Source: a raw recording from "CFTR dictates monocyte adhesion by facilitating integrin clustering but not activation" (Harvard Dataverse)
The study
The authors ask how the chloride channel CFTR, mutated in cystic fibrosis, affects monocyte adhesion and the integrins involved. Flow-chamber recordings were made on three days, with or without the chemokine CCL2 and with 0, 10 or 50 µM CFTR inhibitor.

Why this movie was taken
It is one of several fields of the condition without inhibitor and without CCL2 (the latter inferred from the labels 'NA' and 'Vehicle'), a baseline for the treated conditions. 'Adherence' names the assay, not the behaviour of each cell. The sheets label the run '5P10I'; the paper describes a coating of P-selectin and ICAM-1. The monocytes' source is not recorded for this assay (other folders use human blood monocytes). Single greyscale panel, transmitted light with DIC-like relief; nothing is fluorescently labelled, so integrins cannot be seen. Dark bands at top or bottom appear to be channel walls. Flow runs right to left (inferred). 512 x 512 px, about 0.97 µm per pixel (inferred); 30 raw frames, 0.1 s apart, 0 to 2.9 s (rate inferred). Shear stress and time since perfusion began are unknown. Fixed contrast, no registration or shading correction.

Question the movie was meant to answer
Under flow, without CCL2 or inhibitor, how do individual monocytes behave at the coated surface: do they stay in place, move along it, or pass through the field, and how fast?

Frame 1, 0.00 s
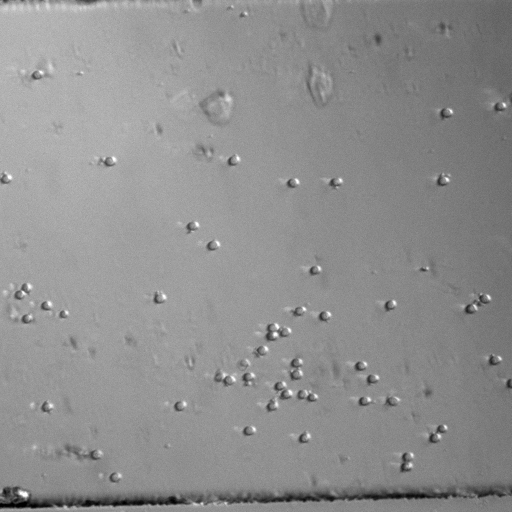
Monocytes are being carried over a surface that mimics inflamed endothelium, and the question is how well they can hold on. The reported coating offers two kinds of ligand. In leukocytes generally, P-selectin binds PSGL-1 on microvilli through fast bonds that capture cells and let them roll, while ICAM-1 binds β2 integrins such as LFA-1 and Mac-1. Those integrins hold firmly only once activated, classically by chemokine signals such as CCL2. With neither CCL2 nor CFTR inhibitor here, the field shows what selectin bonds and basal or selectin-triggered integrin activity can sustain against drag, the baseline for asking whether CFTR alters adhesion.

Roughly fifty monocytes lie in focus near the coated surface, singly and in pairs or small groups, densest in the lower middle of the channel. Nearly all are compact and round, about 10–12 µm across, with little sign of the flattening that follows prolonged firm adhesion. The groups may reflect captured cells slowing or recruiting others, but chance or uneven coating would also produce them. Pale streaks on the presumed downstream side are shared by many cells and could be optical, so I would not call them tethers. One frame cannot separate arrested, rolling and passing cells; displacement over the next seconds will.

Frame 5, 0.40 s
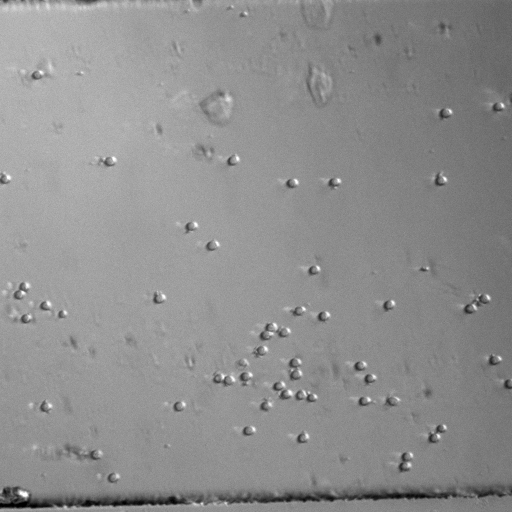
Most monocytes are rolling slowly while still bound, and a minority hold their place. Debris on the surface stays fixed, yet most cells creep about 0.5–2 µm in the presumed flow direction, roughly 1–5 µm/s. An unattached cell shows the contrast: at 0.3 s one smears into a faint streak about 400 µm long in a single exposure, so it moves near 4 mm/s, presumably higher in the flow. Bonds are therefore taking most of the drag on the rollers. A few, such as the pair with a thin feature between them beside the central cluster, show no clear displacement.

Two clustered cells go about 4–6 µm, near 10–15 µm/s, and unevenly: one covers most of its distance early and then slows, while the other moves little at first and accelerates to about 30 µm/s. That fits stochastic loss and renewal of a few bonds, as in P-selectin–PSGL-1 rolling elsewhere, though uneven coating or contact with neighbours could contribute. On one upstream cell, a surface bump shifts forward over the top, suggesting rotation rather than sliding. The stationary cells could be integrin-held or merely pausing on selectin; 0.4 s cannot tell.

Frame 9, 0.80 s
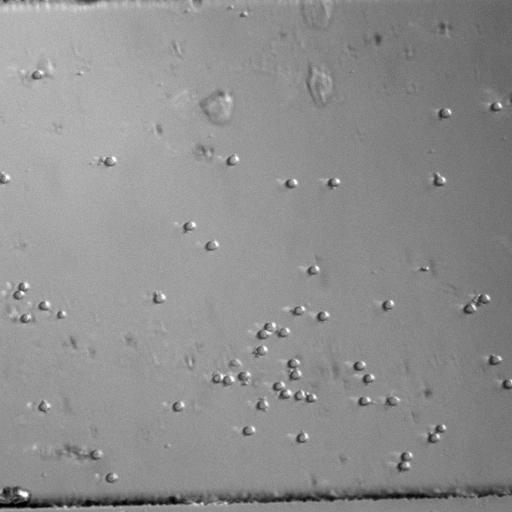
Bonds keep yielding one by one while capture holds: most monocytes creep on by about 0.5–1.5 µm (1–4 µm/s), and none comes free. Unattached cells do pass, but as faint streaks. One enters at 0.6 s and has run out of the downstream side by 0.7 s, covering more than 340 µm in a tenth of a second, over 3 mm/s. That is about a thousand times faster than the rollers, although the cell probably rides higher in the flow. On the upstream monocyte noted earlier, the bump moves farther downstream than the cell body, strengthening the case for rolling rather than sliding.

Speed still varies within individual cells. The faint monocyte in the central cluster, which had almost paused, accelerates to nearly 30 µm/s and then slows, covering about 8 µm. A lower neighbour advances about 4 µm, fastest at the start. Such lurch-and-brake motion fits loss of a trailing bond followed by new, probably P-selectin–PSGL-1, bonds at the front. The faint cell may sit slightly off the focal plane, so its grip could be looser.

The pair joined by the thin feature and several isolated cells remain in place, now for about 0.8 s. This makes brief pauses less likely and basal integrin–ICAM-1 holding somewhat more plausible, though clustered selectin bonds could still suffice.

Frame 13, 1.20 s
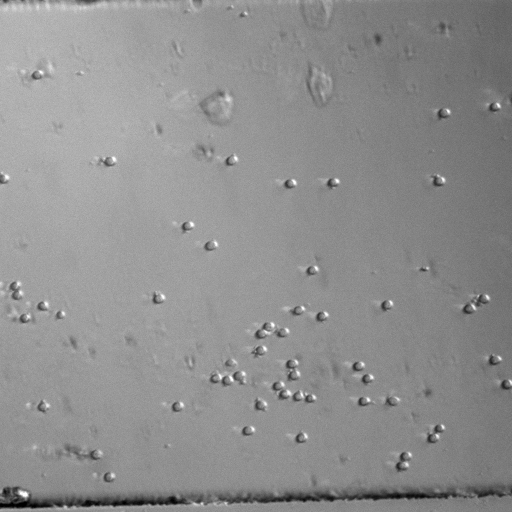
The bonds holding one monocyte in the far-downstream cluster have given way in a burst, but it is still captured. The upper cell of a touching pair creeps at about 10 µm/s for 0.1 s, then runs at roughly 25 µm/s and slows slightly, covering 7–8 µm. Its partner creeps less than 2 µm, so the mobile cell passes from its upstream to its downstream side. Two cells sharing nearly the same flow and patch of coating thus differ several-fold, which favours chance bond rupture over local drag, though the mobile cell could also be pivoting around its slower neighbour.

In the central cluster the faint cell advances only about 4 µm, braking from its earlier lurch without stopping, as expected if new selectin bonds keep replacing lost ones. The lower neighbour that had lurched with it has settled to about 1.5 µm, while another nearby cell now speeds up and covers 4–5 µm, so fast phases pass from cell to cell. Most others still creep 0.5–1 µm.

Several isolated cells and the upstream member of the pair with the thin feature have held for 1.2 s, making stable, possibly integrin-supported adhesion more plausible but unproven. The pair's downstream member has crept about half a micrometre. No cell visibly detaches.

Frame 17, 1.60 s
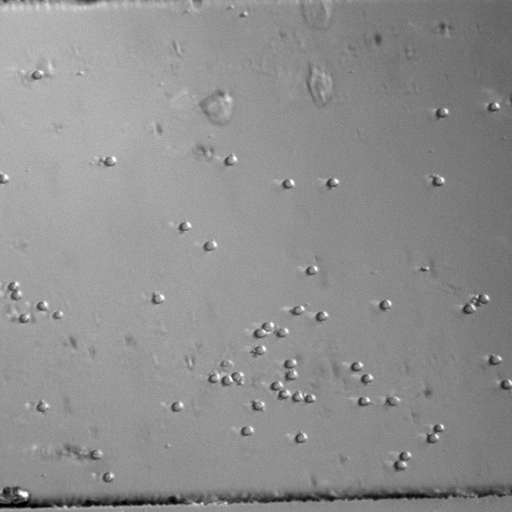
New bonds have restrained the monocyte that ran past its partner in the far-downstream cluster. From about 25 µm/s it has fallen to roughly 5 µm/s, advancing only about 2 µm beside a partner that moves just over 1 µm. Its burst was therefore a transient loss of grip, not the start of release. Probably fresh P-selectin–PSGL-1 bonds took up the load, although contact with its neighbour could have helped.

The faint cell in the central cluster now rolls at about 10 µm/s, covering some 4 µm without a lurch as large as before. Even turnover of a few bonds would explain this, as would a looser hold. The other cells around it have settled to about 1–3 µm, so fast phases seem to be temporary states of individual cells.

Several isolated monocytes and the upstream member of the pair with the thin feature still do not move after 1.6 s, consistent with basal integrin–ICAM-1 support but not proof of it. The downstream member is not fixed: it creeps steadily at about half a micrometre per second, so some cells that seemed arrested are only very slow. No monocyte visibly detaches.

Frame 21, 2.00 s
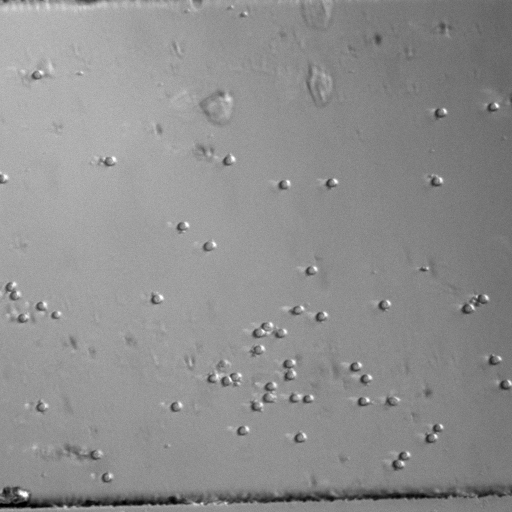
One monocyte in the central cluster has suddenly lost most of its grip. It creeps for about 0.2 s at roughly 10 µm/s, then smears into a pale, indistinct shape and reappears about 12 µm farther downstream, averaging roughly 60 µm/s. This is the fastest run so far by a captured cell. The smear could mean movement during the exposure, a brief lift from the focal plane, or both. Probably its last load-bearing bonds broke together, letting it skip rather than roll. It ends paler than its neighbours, beside another bound cell, so whether it has been recaptured is still open.

The touching neighbour just above it speeds up over the same 0.4 s, from about 7 to over 20 µm/s, so contact may have linked the two. The two cells behind it advance only about 2 µm, so flow alone does not set when grip fails. Two isolated cells average about 9 µm/s.

From 1.8 s a freely carried cell runs close along the lower channel wall at roughly 0.7–0.9 mm/s. Its speed, more than ten times that of the skip, suggests the skipping cell stayed partly restrained or very near the surface.

Several isolated cells and the upstream member of the pair with the thin feature have now held for 2 s, so weak and firmer adhesion coexist without CCL2.

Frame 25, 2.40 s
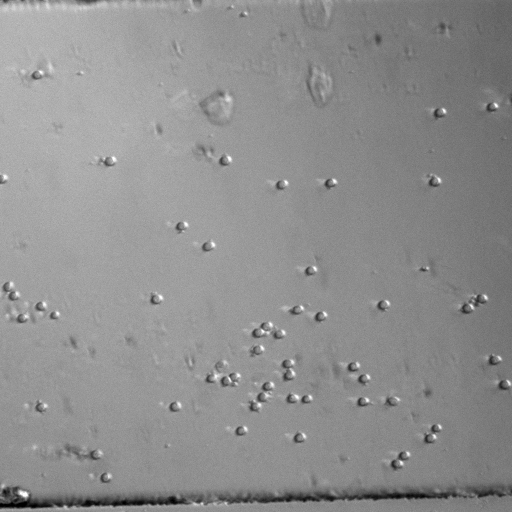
Bonds have caught the monocyte that skipped through the central cluster, though its hold is still weak. It creeps only about 3 µm over 0.3 s, near 8–10 µm/s, then slips roughly another 2–2.5 µm in the last 0.1 s and ends almost touching the next cell downstream. The 12 µm skip therefore led to recapture rather than release. New P-selectin–PSGL-1 bonds probably formed quickly because the cell stayed within reach of the coating, but too few formed to stop the next slip. Contact with nearby cells could also have slowed it.

The neighbour above it slows to some 6–7 µm/s. Most other rolling monocytes advance 0.5–1.5 µm, while one isolated upper cell continues at about 8 µm/s.

The free cell along the lower channel wall keeps a steady 0.9 mm/s until it swerves around a deposit on the wall. At 2.4 s it is sharp rather than streaked, abruptly slowed just past the deposit at the edge of view. The deposit may have blocked it, sheltered it from flow or offered something to bind. One or two fainter streaks cross mid-channel at 2.2–2.3 s, above 2 mm/s.

Several isolated cells and the upstream member of the pair with the thin feature have held for 2.4 s, while the downstream member has crept about 1.5 µm. None of the slow rollers has clearly become firmly arrested, and none visibly detaches.

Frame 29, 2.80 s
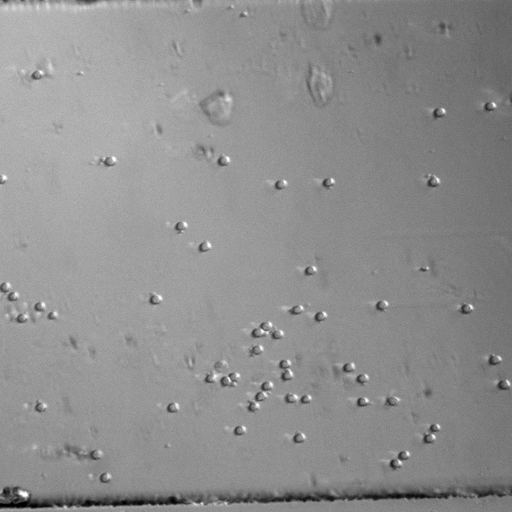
One monocyte has lost its hold completely, the first clear release in this movie. The upper cell of the tight pair on the upstream side creeps about 2–3 µm over 0.3 s, speeding up from about 6 to over 10 µm/s, and is gone 0.1 s later, along with small particles between it and its partner. The partner barely moves, so flow alone does not explain the loss. Probably the last few P-selectin–PSGL-1 bonds broke before new ones formed, with no engaged integrin to back them up.

A streak at least 140 µm long starts at the partner and fades downstream. It is probably the freed cell blurred during the exposure, already faster than 1 mm/s, with the fading suggesting that it lifts off the surface. Two more streaks enter from upstream at the same moment, one in mid-channel and one near the lower wall, so other unattached cells are passing.

The cell slowed past the wall deposit slips out of view by 2.7 s. The central-cluster cells move no more than about 3 µm, so the earlier skip has not led to release. A few other rollers reach 9–12 µm/s. In the pair with the thin feature, only the upstream cell is still fixed at 2.8 s; its mate has crept about 2 µm.

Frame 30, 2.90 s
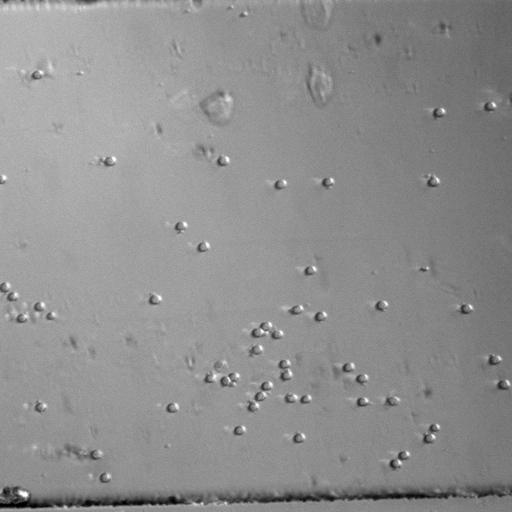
The attached monocytes hold through this last 0.1 s: most advance 0.5 µm or less, while one isolated cell and one in the far-downstream cluster move 1–2 µm, about 15 µm/s. The freed cell's site stays empty beside its still-bound partner, confirming release. A faint streak continues along its path and out of the field, some 260 µm in 0.1 s. If this is the same cell, it now exceeds 2.5 mm/s, probably because it has risen into faster flow. The cell that skipped through the central cluster barely moves, so it remains captured.

The streak in mid-channel advances at least 150 µm, about 1.5 mm/s, and the one near the lower wall about 260 µm or more. These unattached cells travel several hundred to over a thousand times faster than typical rollers. They could ride higher in the flow, so bonds need not account for the whole difference.

Without CCL2, these monocytes thus mostly roll slowly and irregularly, probably on P-selectin–PSGL-1. A minority, including the upstream member of the pair with the thin feature, stay in place throughout. Integrin holding is plausible there, but 2.9 s without labels cannot establish it.

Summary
P-selectin on the coating probably captures these monocytes through PSGL-1, and turnover of a few bonds lets most creep downstream. Over 2.9 s most advance 4–12 µm (about 1.5–4.5 µm/s), and the fastest bound cells about 20–25 µm. A surface bump that shifts from the trailing to the leading side of one cell supports rolling rather than sliding.

Grip fails unevenly. One monocyte bursts to 25 µm/s near 1.2 s, then slows. Another skips about 12 µm between 1.8 and 2.0 s and is recaptured. One upstream cell is lost by 2.8 s while its partner stays bound, and leaves as a streak faster than 1 mm/s. Unattached cells pass through the field from the start, blurred into faint streaks at roughly 1–4 mm/s.

About five cells stay in place throughout. In the pair with the thin feature only the upstream member is fixed, while the other creeps about 2 µm. Basal integrin–ICAM-1 holding could explain the fixed cells, and P-selectin contact alone can activate β2 integrins locally within a second in neutrophils (PMC9692129), but nothing here shows it.

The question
The movie shows all three behaviours. Most monocytes move along the surface, typically at 1.5–4.5 µm/s, with a few averaging 5–9 µm/s and brief bursts to 25–60 µm/s. Comparing 0.00 with 2.90 s shows this, and 0.80–2.40 s shows the irregularity. About five of roughly fifty stay in place to within about 1 µm. One clearly detaches (present at 2.70 s, absent at 2.80 s). At least eight other cells appear to pass through as streaks, for example at 0.3, 0.6–0.7, 1.8–2.4 and 2.8–2.9 s. The slowest, hugging the side wall, goes about 0.9 mm/s; most exceed 2 mm/s. Their height is unknown, and fainter ones may be missed.

Absolute speeds depend on the inferred scale and frame rate. The clip is too short to establish firm arrest, cannot identify integrins, and cannot by itself show what CFTR does.

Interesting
1. Touching monocytes often swing around each other. In at least three pairs, one cell moves from beside or upstream of its partner to its downstream side. Cell–cell adhesion or hydrodynamic shielding could couple them. The rearrangement is clear, its cause is not, and another close pair drifts apart. Blocking L-selectin or PSGL-1, or diluting the cells, would help separate these.

2. Surface material may hold or slow cells without integrins. At least three of the fixed monocytes lie against it, though it may be their own residue. A free cell running along the side wall swerves at a deposit and drops from about 0.9 mm/s to near rest for 0.1–0.2 s before leaving the field. The number is small. β2-integrin blockade, EDTA and ICAM-1-free coating would test it.

3. A skip can end in recapture: the cell that ran 12 µm was back near 8 µm/s by 2.1 s, near bound neighbours. Rebinding to the coating is likely, and braking by neighbours is possible. Faster imaging with labelled microvilli, at varied P-selectin density and cell spacing, would distinguish them.

